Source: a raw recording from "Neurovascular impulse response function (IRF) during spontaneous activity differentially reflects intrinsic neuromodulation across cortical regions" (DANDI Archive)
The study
The authors image the dorsal cortex of awake, head-fixed mice with a wide-field microscope during spontaneous activity, to relate neuronal calcium, blood-borne signals and release of norepinephrine or acetylcholine to arousal.

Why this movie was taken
It is one of many resting-state recordings, not chosen for what it shows, and may be uneventful. Female Thy1-jRGECO1a mouse, about 4 months old, with a GRAB-NE sensor; no stimulus. One of two imaged hemispheres, front up, midline at right. Four simultaneous panels of the same field, brighter meaning more, left to right: neuronal calcium (jRGECO1a dF/F, -4.6 to +11.2%); norepinephrine (GRAB-NE dF/F, -4.4 to +4.0%); total hemoglobin change (blood volume, -2.1 to +3.0 uM); deoxyhemoglobin change (-4.8 to +4.5 uM). Processed change-from-baseline movies, smoothed; two frames of a 10 Hz recording averaged, so 0.2 s per frame, 0 to 37.4 s, excerpted from a longer run. Single cells are not resolved; scale not recorded; black is outside the brain mask. Vessel outlines or dimming in panels 1-2 can be artefacts; motion and bleaching were not corrected for this clip. Pupil diameter (fraction of eye diameter; run median 0.37) is about 0.5 early, highest at 9-10.5 s (0.53), and 0.33 at the end; whisking stays low (0.05-0.17, run maximum 1.00).

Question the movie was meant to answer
How do calcium, norepinephrine and hemoglobin signals vary over time and across cortical regions, and how do they relate to each other and to arousal?

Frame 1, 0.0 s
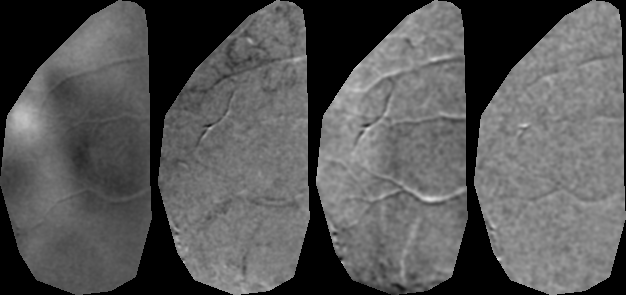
The dorsal cortex of an awake mouse combines three interacting systems here: excitatory, mainly pyramidal, neurons whose pooled spiking and dendritic activity raises jRGECO1a calcium; locus coeruleus axons that release norepinephrine onto the whole sheet, reported by GRAB-NE; and pial and penetrating vessels that supply it. In other work, local activity dilates arterioles within about a second, raising total hemoglobin and, as fresh blood overshoots oxygen use, lowering deoxyhemoglobin; norepinephrine rises with arousal and can constrict vessels. This recording asks how these signals covary, by region and with arousal, when nothing is imposed.

At this moment the pupil is fairly wide but whisking is low, so the mouse is probably alert and quiet. Neuronal activity is regional: calcium is highest in a lateral patch, probably face or whisker somatosensory cortex, moderate frontally, near baseline posteriorly and below it in medial cortex. GRAB-NE is about 1% below baseline on average, lowest in frontal and lateral tissue, so it has no hotspot matching calcium. It is lowest just where blood volume is highest, and hemoglobin absorbs its light, so this pattern need not be norepinephrine. Blood volume is modestly higher in lateral and frontal tissue than in medial cortex, loosely following calcium, though paired bright and dark edges along large vessels suggest slight movement. Deoxyhemoglobin is almost flat. One frame cannot show which signal leads.

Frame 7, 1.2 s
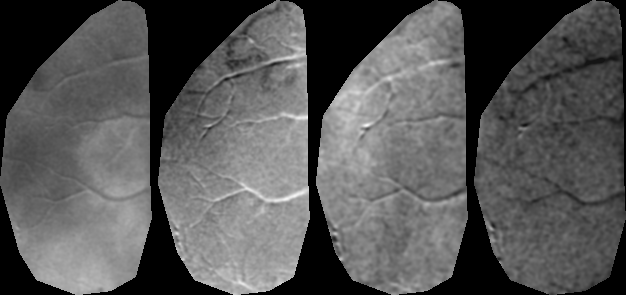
Cortical activity switches territory: lateral neurons quieten while medial and posterior neurons become active. The lateral calcium patch lasts until about 0.4 s and is gone by 0.6 s. A rounded medial area, initially among the quietest, then rises as a unit, peaking near 1.0 s and easing by 1.2 s while posterior cortex stays raised. Its sharp lateral edge suggests a shared-input territory, perhaps limb or trunk somatosensory cortex, rather than a wave spreading through tissue.

From about 0.8 s norepinephrine climbs broadly, most in medial and posterior cortex and least laterally. Locus coeruleus release could do this, but the similarity to the calcium pattern leaves room for signal crosstalk.

Blood volume remains highest laterally after neurons there have quietened, fitting a delayed vascular response. Deoxyhemoglobin falls almost uniformly, by over 2 uM at 1.2 s, with hardly any rise in volume, so the blood itself is better oxygenated. Faster flow could do this, but so could a deeper or faster breath, because breathing alone changes arterial and cortical oxygen in awake mice (PMC6893036). Because the fall ignores the calcium borders, the medial burst alone does not explain it.

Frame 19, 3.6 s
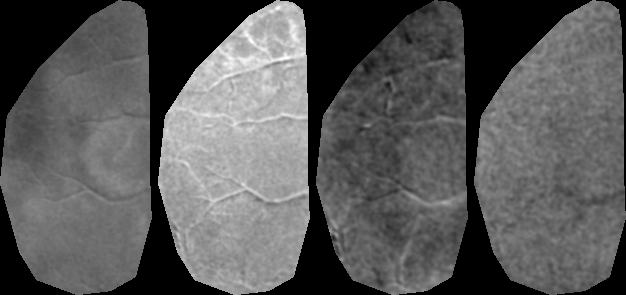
Medial cortex fires again, twice. Calcium there sags by 1.6 s as a frontolateral group activates briefly, rises to a first peak near 2.2 s that is hardest along the lateral rim, rises again at 2.8 s, and has mostly faded by 3.6 s. Recurrence within the same sharp border supports a fixed territory, though uneven indicator expression could also sharpen it.

GRAB-NE sags until about 1.8 s, then jumps above baseline within 0.4 s, dips near 3.2 s and is high again by 3.6 s, especially frontally, while calcium declines. That weakens simple calcium crosstalk and would fit locus coeruleus output in a mouse whose pupil is wide.

Blood volume, however, drops at the same moments that GRAB-NE rises, at 2.0-2.4 s and again by 3.6 s, and recovers between. Norepinephrine-driven constriction should follow the transmitter with a delay, so a simultaneous mirror image points to incompletely corrected hemoglobin absorption. Within the second fall the medial territory's core keeps relatively more blood at 3.2-3.6 s, plausibly a local vascular response to its bursts.

Deoxyhemoglobin bottoms at 1.6-1.8 s, deepest in the large veins, then recovers only part of the way, so the tissue is still better oxygenated than baseline at 3.6 s.

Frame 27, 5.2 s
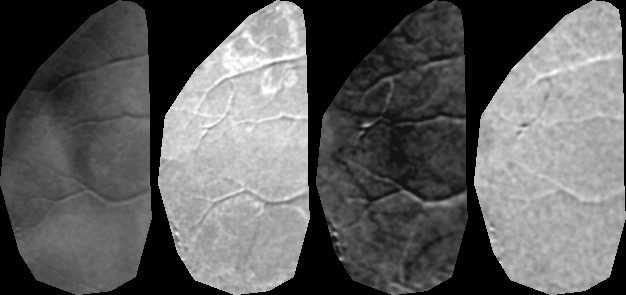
The cortex moves into a low-supply phase. Blood volume falls by 3.8 s and stays low across nearly the whole sheet, while deoxyhemoglobin climbs from still below baseline, through it near 4.8 s, to clearly above it, including along the large veins. Together these mean oxyhemoglobin is dropping: flow has probably fallen relative to oxygen use, or less oxygen is arriving in the blood. Because this ignores calcium borders and follows seconds of high GRAB-NE with a wide pupil, adrenergic constriction is a candidate, though rebound after the earlier oxygen surplus could also contribute.

Norepinephrine signal peaks near 4.0 s and then holds a high plateau, strongest frontally. It does not rise further as blood volume reaches its lowest at 5.2 s, so hemoglobin absorption alone poorly explains its level.

Neurons meanwhile remain regional. Posterolateral cells activate at 4.2 s, then the probable face or whisker territory is strong at 4.6-5.0 s and falls back sharply by 5.2 s, while medial cells subside. Volume is least reduced laterally, perhaps the start of a local dilation opposing the global fall.

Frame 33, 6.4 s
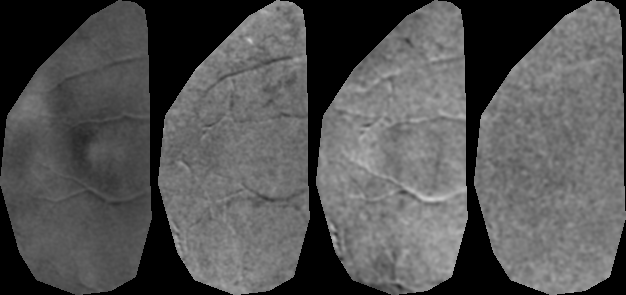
The cortex is resupplied within about a second. Blood volume rebounds above baseline across the sheet, while deoxyhemoglobin peaks near 5.6 s and then falls to below baseline, so oxygenated blood is arriving. The draining veins swing further than tissue and stand out as deoxygenated until about 6.2 s, but they turn at nearly the same time. Refilling leads in lateral tissue, about a second after its neurons were active, and lags in the sharply bordered medial territory. That suggests local dilation on top of a global release from constriction or vasomotion.

GRAB-NE collapses over the same interval, remaining higher medially where volume lags. Falling norepinephrine could relax vessels, but this close mirror image makes hemoglobin absorption a more serious explanation than my last note allowed.

Neurons show a global change too. After the medial territory's lateral rim fires briefly at 5.4 s, calcium falls below baseline almost everywhere at 5.6-6.2 s, deepest laterally, so a widespread lull in firing coincides with the oxygen low and its recovery. Reduced oxygen use could help the recovery, but a lull cannot by itself refill vessels. By 6.4 s the medial rim is the quietest tissue while a frontolateral patch activates.

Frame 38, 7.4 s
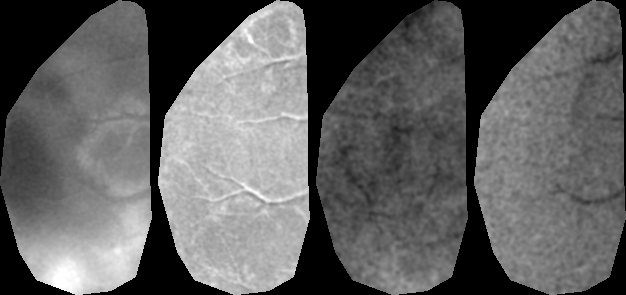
Posterior neurons, probably visual and neighbouring medial cortex, fire together in the strongest burst so far. Calcium there starts rising at about 7.0-7.2 s and surges by 7.4 s. Before that, activity passes from a lateral patch (6.6 s) to the medial territory and a frontal band (6.8-7.0 s), while lateral cortex falls silent. By 7.4 s the medial rim outshines its core, so the territory is not always one unit.

Blood volume reverses again, falling frontally from 6.6 s and nearly everywhere by 7.4 s. It is least reduced posteriorly, but that difference precedes the burst, so is not its vascular response. Deoxyhemoglobin dips around 6.8-7.0 s, then recovers laterally while medial tissue and probable draining veins remain better oxygenated, consistent with delayed washout of the earlier inflow.

GRAB-NE climbs as volume falls, both leading frontally. Norepinephrine-driven constriction remains possible, but this second tight mirror image within two seconds strengthens the absorption explanation.

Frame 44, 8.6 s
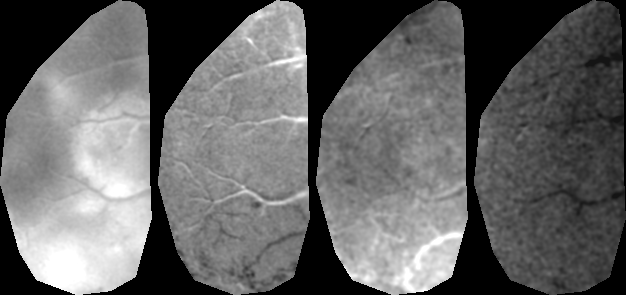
Posterior cortex now shows the clearest neurovascular response so far. Its neurons peak near 7.6 s and stay active; blood volume there rises from about 8.0 s, and a curved posteromedial vessel fills strongly by 8.4 s, about a second after the calcium surge. Because that vessel gains hemoglobin without becoming more deoxygenated, it is probably a dilating artery feeding the active region.

Volume also recovers elsewhere by 8.4 s, except frontally, while deoxyhemoglobin drops across the sheet from 8.0 s, deepest by 8.6 s medially and in probable draining veins. So a global gain in oxygenation again accompanies the local response.

GRAB-NE falls from 8.2 s, most posteriorly, and darkens along that same filling artery. This is the best evidence yet that hemoglobin absorption shapes the signal, although a real fall in norepinephrine is not excluded.

At 8.6 s the activity stops being regional: the medial territory, until then active mainly at its rim, fires throughout, posterior calcium resurges, and frontal, frontolateral and lateral cells rise with them. This sheet-wide surge begins after the oxygenation, though the earlier posterior burst could have contributed to it.

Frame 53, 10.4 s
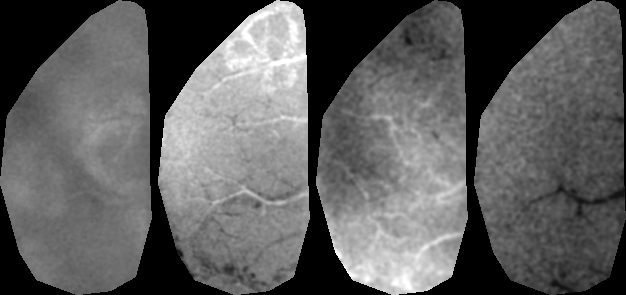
The whole imaged cortex fires together, in by far the largest neuronal event so far, just as the pupil reaches its widest. Calcium rises from 8.6 s and peaks near 9.0 s, when almost all of the sheet is active: posterior cells and the medial territory, hardest along its rim, are strongest, and frontal and lateral cells join. Posterior cells fade first; the rest hold until about 9.8 s and fall within half a second. A burst this wide during peak arousal suggests a brain-wide drive, such as ascending arousal systems or movement, rather than medial input alone, although measured whisking rises only slightly.

Vessels answer region by region. Branching vessels, probably arterioles, fill across the medial territory from 9.4-9.6 s and stay filled after calcium collapses, and posterior filling spreads from the curved artery. Frontal volume instead falls to a deep low while its own neurons are active, and lateral volume falls too, so these vessels probably constrict or cede blood. In other awake mice, locomotion likewise dilates limb cortex but not frontal cortex (PMC6893036). Deoxyhemoglobin is lowest at 9.0 s, recovers first frontally and laterally, and stays low posteriorly and in the vein there.

GRAB-NE rises frontally and laterally and falls posteriorly, still mirroring blood volume. Norepinephrine release is plausible at this pupil size, and would suit frontal constriction, but absorption predicts the same map.

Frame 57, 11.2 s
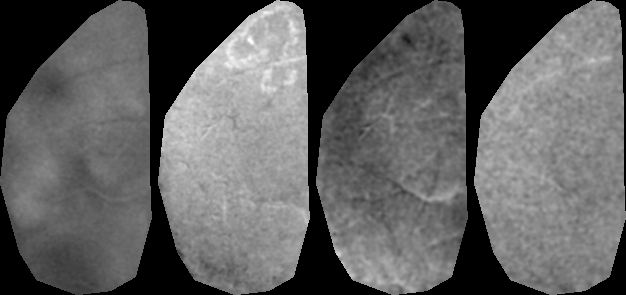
The cortex is using up the oxygen surplus left by the recent sheet-wide burst. Posterior blood volume subsides, spreading the low-volume state already present frontally and laterally, while deoxyhemoglobin climbs back: by 11.2 s it is slightly above baseline frontally and laterally but still a little below it medially and posteriorly, where inflow was greatest. The vein between the medial and posterior territories loses its oxygen-rich signature by about 11.0 s along with the tissue around it; a frontal vein is by then slightly deoxygenated. Medial vessels stay relatively full, especially along the posterior border, although paired edges there suggest some movement.

Neurons return to regional activity at a lower level: posterolateral cells peak near 10.8 s and fade, while posterior cells fall below baseline, deepest at 11.0 s. Posterior volume was already falling, so it more likely follows the end of the earlier burst than this new silence.

GRAB-NE becomes more uniform as posterior volume drops, and its bright line along the vein disappears as the vein's oxygenation normalises. Blood oxygenation, as well as volume, therefore probably leaks into that signal, though the raised tissue level could still include norepinephrine.

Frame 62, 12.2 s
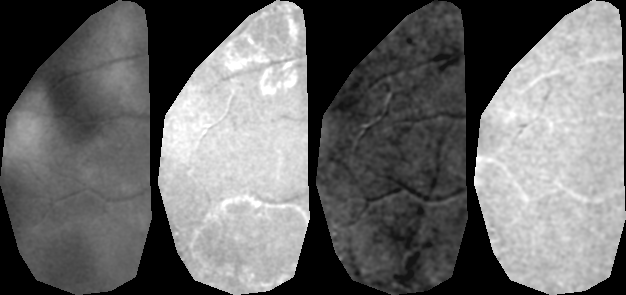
The cortex enters another low-supply phase, two to three seconds after its largest burst ended. Blood volume falls everywhere, frontal and lateral tissue leading and posterior tissue holding out until about 11.8 s, while deoxyhemoglobin climbs fastest after 11.8 s. Oxyhemoglobin must be dropping, so flow has probably fallen below oxygen demand. By 12.2 s the frontal vein, a lateral branch and the vessel along the medial-posterior border all stand out as deoxygenated, as expected of draining veins; the border vessel is therefore a vein, and paired edges along it come from movement.

Timing and breadth suggest a post-burst undershoot: vessels rebound to constriction after strong inflow while energy use may still be raised. In mouse cortex, vessel constriction after activity can be driven by neuropeptide Y from inhibitory neurons (PMC4933561). Norepinephrine-driven constriction after the pupil's peak, vasomotion or a pause in breathing could add to it.

GRAB-NE rises over the same second to its highest level so far, but falling absorption predicts that too. Neurons no longer act together: posterolateral activity gives way to a lateral patch at 12.2 s beside a sharply quiet strip, too late and too local to cause the deoxygenation.

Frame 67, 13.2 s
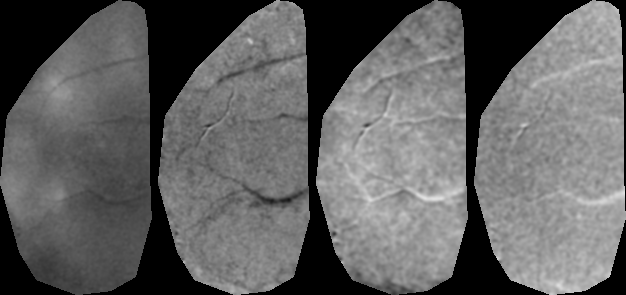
The cortex is resupplied again, ending its deepest low-supply phase. Blood volume bottoms near 12.4 s and climbs above baseline by 13.2 s. Lateral and medial tissue lead, while the posterior edge refills last. Deoxyhemoglobin peaks at 12.6 s, about 4 uM above baseline, then returns almost to baseline as fresh blood presumably washes it out, while the frontal vein and the vein along the medial-posterior border stay deoxygenated a few tenths of a second longer, as expected if new blood reaches veins last.

GRAB-NE collapses from near its highest to about baseline between 12.6 and 13.0 s, and below it by 13.2 s. The veins richest in deoxyhemoglobin stand out in it as dark lines, again pointing to hemoglobin absorption. Falling norepinephrine could still help relax vessels.

Neurons do not drive this globally: the lateral burst ends by 12.4 s, medial cells along the posterior rim activate weakly, then the sheet is largely quiet until frontolateral and posterolateral patches appear by 13.2 s. The lateral burst might have helped lateral tissue refill early. Release from a rebound constriction after the earlier sheet-wide burst, or slow vasomotion, would fit better.

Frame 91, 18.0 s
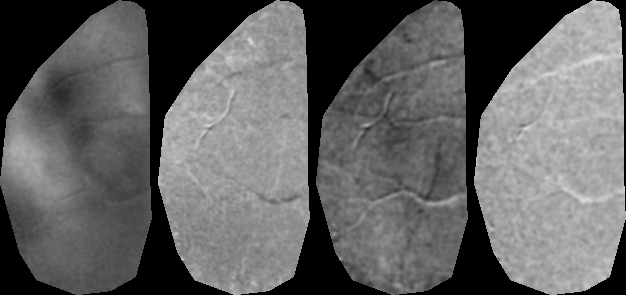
The cortex swings through further supply cycles, ending low on oxygenated blood. Deoxyhemoglobin dips near 13.8 s and rises modestly by 14.4-15.2 s as volume sags; volume recovers posteriorly and medially by 16.4 s as deoxyhemoglobin drops across the sheet; then volume falls to a trough at 17.4 s. By 18.0 s volume is already recovering but deoxyhemoglobin is high in tissue and draining veins, so flow has probably been below demand. These cycles are two to three seconds apart, with no fixed rhythm.

A straight vessel in the medial territory has carried less hemoglobin than its surroundings since about 11.4 s and stays depleted through 18.0 s, without a clear deoxyhemoglobin trace. That suggests a constricted arteriole, the most direct sign yet of active constriction.

A lateral patch fires near 14.0 s and a frontolateral one at 14.4 s. Medial neurons, with a posterior patch, fire at 15.4-15.6 s and are quiet by 16.4 s; the refilling there could be partly their response, but the oxygenation is global. Lateral activity then grows into a broad patch beside a quiet frontolateral strip.

GRAB-NE again mirrors volume, darkest posteriorly at 16.4 s, so norepinephrine as the constrictor remains unproven.

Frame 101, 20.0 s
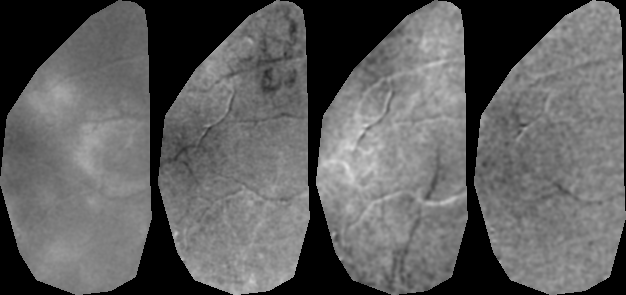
Lateral cortex now gives the clearest local vascular response since the posterior one. Its neurons, probably whisker or face cortex, fire strongly at 18.2-18.8 s, fall silent with the rest of the sheet at 19.0 s, and fire again at 19.2 s before quietening. Blood volume there rises from about 18.4 s, leads the rest of the cortex, and branching vessels, probably arterioles, stay filled through 20.0 s. Deoxyhemoglobin falls across the sheet, lowest laterally by 20.0 s, and the posterior-border vein changes from deoxygenated to relatively oxygen-rich. A wider flow increase therefore accompanies the local dilation.

GRAB-NE darkens along those same lateral vessels, as hemoglobin absorption predicts; a local norepinephrine drop would not trace them.

Medial and posterior neurons fire together by 19.6 s, while posterior blood volume is still at its low. By 20.0 s only the medial rim stands out, beside a new frontolateral patch. Volume then recovers, but the straight medial vessel and a posterior one stay depleted, consistent with persistent arteriolar constriction. Paired edges on transverse vessels throughout come from a rhythmic front-to-back movement of the brain, about one cycle every two seconds, which cannot fake depletion in a vessel running lengthwise.

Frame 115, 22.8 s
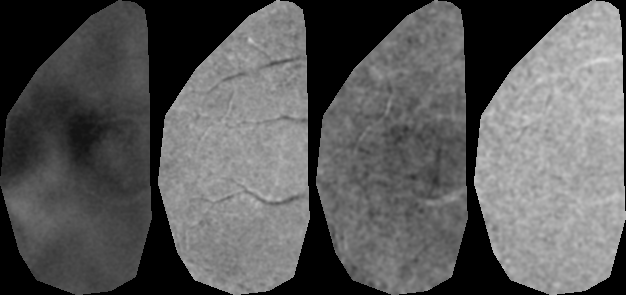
The cortex uses up another brief oxygen surplus, then becomes both poorly supplied and unusually quiet. Blood volume peaks near 20.2 s, while deoxyhemoglobin is lowest around 20.8 s, deepest in probable draining veins. As volume falls, deoxyhemoglobin passes baseline by 22.4 s and is high everywhere at 22.8 s.

Medial neurons and a posterior patch fire at 21.0 s, yet posterior volume falls by 21.8 s and medial volume is especially low at 22.8 s. Any local dilation was therefore outweighed by wider flow reduction, probably vasomotor constriction. After a frontolateral burst at 21.6-21.8 s, neurons quieten widely, most along the medial territory's lateral rim from 22.4 s and in lateral cortex, while posterolateral cells are least suppressed. Rising deoxyhemoglobin could dim jRGECO1a, but the veins, where it changes most, barely dim, so this patchy dip is probably neuronal; rising oxygen demand is an unlikely cause of the deoxygenation.

GRAB-NE jumps from its low at 20.4 s to near baseline at 21.0 s, then stays flat although volume keeps falling. Its veins turn from bright at 21.0 s to dark at 22.8 s, opposite to deoxyhemoglobin. Volume alone therefore does not set it; blood oxygenation, or less norepinephrine as the pupil narrows, could offset the expected rise.

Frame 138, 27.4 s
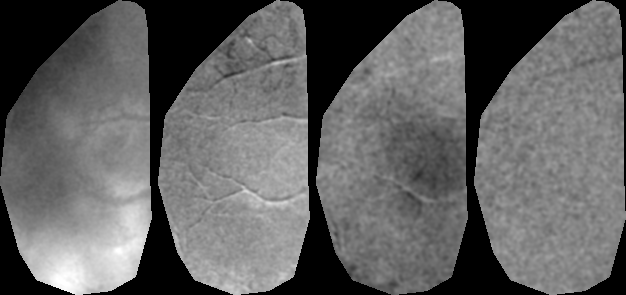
The medial territory now holds less blood than the cortex around it, while posterior neurons ignite. Blood volume, already low medially, falls further by 23.4-23.6 s, recovers widely by 24.4 s with branching vessels full, then drops again by 25.8 s. Frontal and lateral tissue refill by 27.4 s, but medial volume stays below baseline.

Neuronal silence deepens and travels: lateral cortex and the medial territory are both deeply quiet at 23.4 s, leaving an active strip between them; the medial rim then fires briefly at 23.6 s and is silent again at 25.0-25.2 s. Since the rim was silent before as well as after that burst, it looks like the rim alternating between quiet and active states more than the burst causing the silence. Reduced drive may prolong the medial blood deficit.

Deoxyhemoglobin dips as vessels fill, climbs to a peak at 26.0 s and is slightly below baseline by 27.4 s, before the posterior burst could have evoked a response.

Activity passes through frontolateral, lateral and posterolateral patches before this burst, which rivals the one near 7.6 s; posterior volume has not yet followed.

GRAB-NE stays brighter in a medial oval matching the blood deficit, again favouring hemoglobin absorption over regional norepinephrine release.

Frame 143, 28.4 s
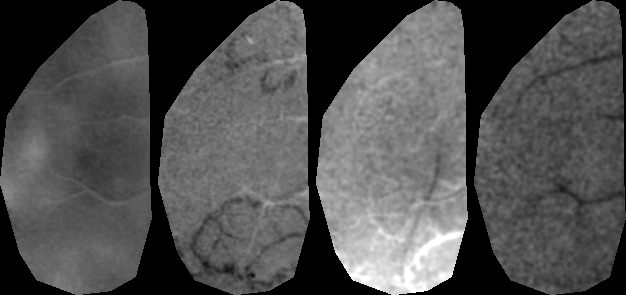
Posterior neurons have now evoked the vascular response that was pending, repeating the sequence near 8 s. Their calcium peaks around 27.6 s and is near baseline by 28.4 s. The curved posteromedial artery begins to fill at 27.8-28.0 s and is strongly filled by 28.4 s, with branches and surrounding tissue following, so dilation builds as its trigger ends. Volume also rises elsewhere, and the medial deficit largely refills. Medial neurons had fired with the posterior ones at 27.4-27.6 s, so that refilling, about a second later, could be partly their own response as well as the wider rise.

Deoxyhemoglobin has been falling since about 26 s and drops fastest after 27.8 s, everywhere and most in the draining veins, so the posterior response rides on a sheet-wide gain in oxygenation that began before it. A straight vessel crossing from medial into posterior cortex nonetheless looks depleted, without a deoxyhemoglobin trace. It may be an arteriole staying constricted beside a dilating one.

GRAB-NE darkens along the curved artery and branching posterior and frontal networks, while veins brighten; hemoglobin explains this better than norepinephrine. Neuronal activity moves to a lateral patch.

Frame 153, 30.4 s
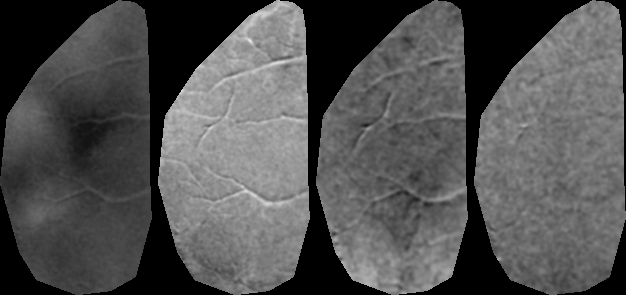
The posterior vascular response peaks and then subsides. The curved artery is fullest from 28.4 to about 29.2 s, more than a second after its neurons peaked, then loses blood steadily until only a faint trace remains at 30.4 s. Elsewhere volume falls first, with the medial deficit returning from 28.6-28.8 s, so local dilation held out against a wider reduction. Oxygenation splits by region: deoxyhemoglobin returns to near baseline frontally and laterally by 29.4 s, while posterior tissue stays about 2 uM below baseline, as expected where inflow is greatest. A second sheet-wide fall in deoxyhemoglobin at 30.0 s then interrupts the recovery, without a matching rise in volume.

Medial neurons, brightest along the lateral rim, burst at 29.2-29.4 s. That rim is already suppressed by 30.0 s and deeply silent by 30.4 s, while lateral and posterolateral patches are active. Withdrawn excitation or recruited inhibition could do this. No clear medial filling has followed.

GRAB-NE's dark posterior network fades with the blood there. The straight vessel's depletion almost disappears at 29.0-30.0 s, so this probable arteriole's constriction relaxes and is not permanent; it runs lengthwise, so the front-to-back movement of the brain is a poor explanation.

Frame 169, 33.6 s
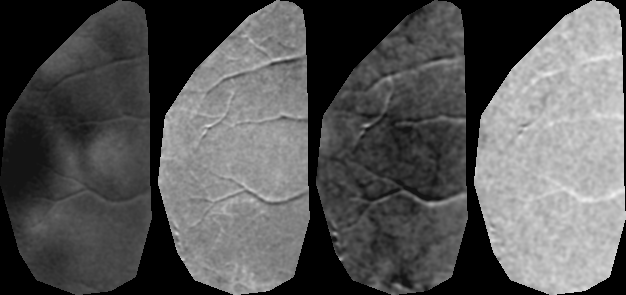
The cortex runs through another supply cycle and ends poorly oxygenated and quiet. Deoxyhemoglobin is high by 31.0 s while medial blood volume is low. Volume recovers by 32.0 s and deoxyhemoglobin eases, with the posterior-border vein swinging further than tissue from deoxygenated at 31.6 s to relatively oxygen-rich by 32.6 s. Volume then falls again, and deoxyhemoglobin is high everywhere by 33.6 s, so flow has probably dropped below demand.

Medial neurons fire weakly at 31.4 s, and their territory remains less filled than its surroundings until about 32.2 s. Any local dilation is therefore small beside the wider swing. Silence then spreads: the medial rim is deeply quiet from 32.4 s, a moderate lateral patch still fires at 33.0 s beside it, calcium falls below baseline nearly everywhere at 33.2 s, and lateral cortex is the deepest by 33.6 s. The medial core and the strip beside it stand out then only because they are less suppressed. So local and mobile a silence is unlikely to come from hemoglobin, and it falls in a period when neurons, oxygenation and pupil are all low.

GRAB-NE dips as blood returns at 32.0 s, but at 33.6 s is no brighter than at 30.4 s despite lower volume. Deoxyhemoglobin absorption, or less norepinephrine, could offset the expected rise.

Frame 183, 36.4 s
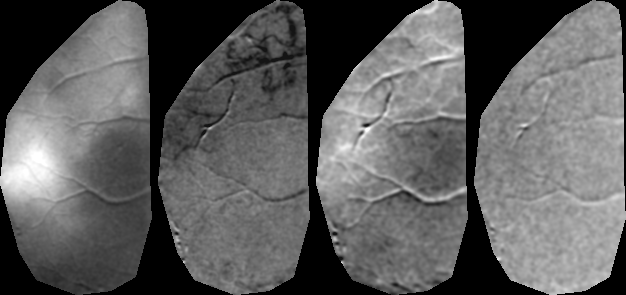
Lateral neurons, probably in whisker or face cortex, rebound from deep silence into one of this clip's strongest, most sustained bursts. The silence shifts frontolaterally by 34.0 s and shrinks by 34.6 s; calcium then starts at the lateral edge at 35.0 s, is already strong at 35.2 s, moves briefly toward the medial border at 35.8 s and peaks at 36.4 s, with frontal cortex recruited from 35.2 s. The medial core and posterior cortex stay quiet. Whisking remains low, so vigorous whisking is an unlikely driver; unmeasured face movement or internal sensorimotor activity could contribute.

Blood volume has been recovering since 33.6 s, before the burst. From 35.2 s it rises first frontally and then, from about 35.6 s, most steeply laterally, as expected of dilation where neurons are active, while the quiet medial territory stays below baseline. Deoxyhemoglobin falls from its 34.0 s high to below baseline laterally but not posteriorly, so fresh inflow is regional.

GRAB-NE drops most where volume rises. Lower norepinephrine would fit a narrowing pupil, but absorption remains likely. The dark frontal loops are the same fixed loops that were bright when the signal was high; they exaggerate the tissue signal around them without matching vessels in the hemoglobin maps, so they are probably places of stronger sensor response, perhaps along surface membranes or vessel walls, not newly filled vessels.

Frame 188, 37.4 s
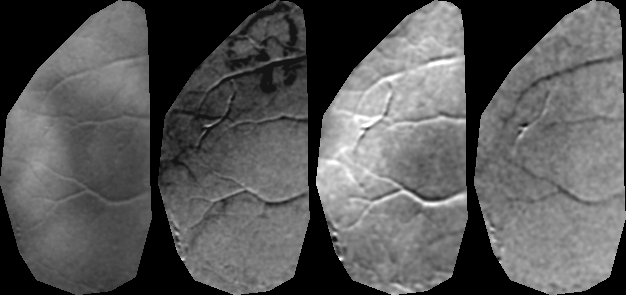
The lateral vascular response now outlasts the neurons that probably triggered it. Lateral calcium drops sharply by 36.6 s, lingers in a smaller patch at 36.8 s and falls to or below baseline by 37.0-37.2 s, before moderate activity returns laterally and frontally at 37.4 s. Lateral blood volume meanwhile climbs to its fullest around 37.0 s, including fine branches that are probably arterioles, and remains high. The quiet medial territory still lacks filling, supporting locally directed dilation.

Deoxyhemoglobin is below baseline laterally, by about 1.3 uM at 37.4 s, slightly below it frontally, and still just above it posteriorly, so oxygen supply exceeds use mainly where neurons and vessels were active. The frontal and posterior-border veins both turn more oxygen-rich by about 37.2 s.

GRAB-NE darkens along the filling lateral branches, then most broadly across lateral and frontal cortex at 37.2 s, as absorption predicts. The narrow pupil also allows a real norepinephrine decline. Its flat darkest areas reach the display floor, so the true depth of this low is hidden.

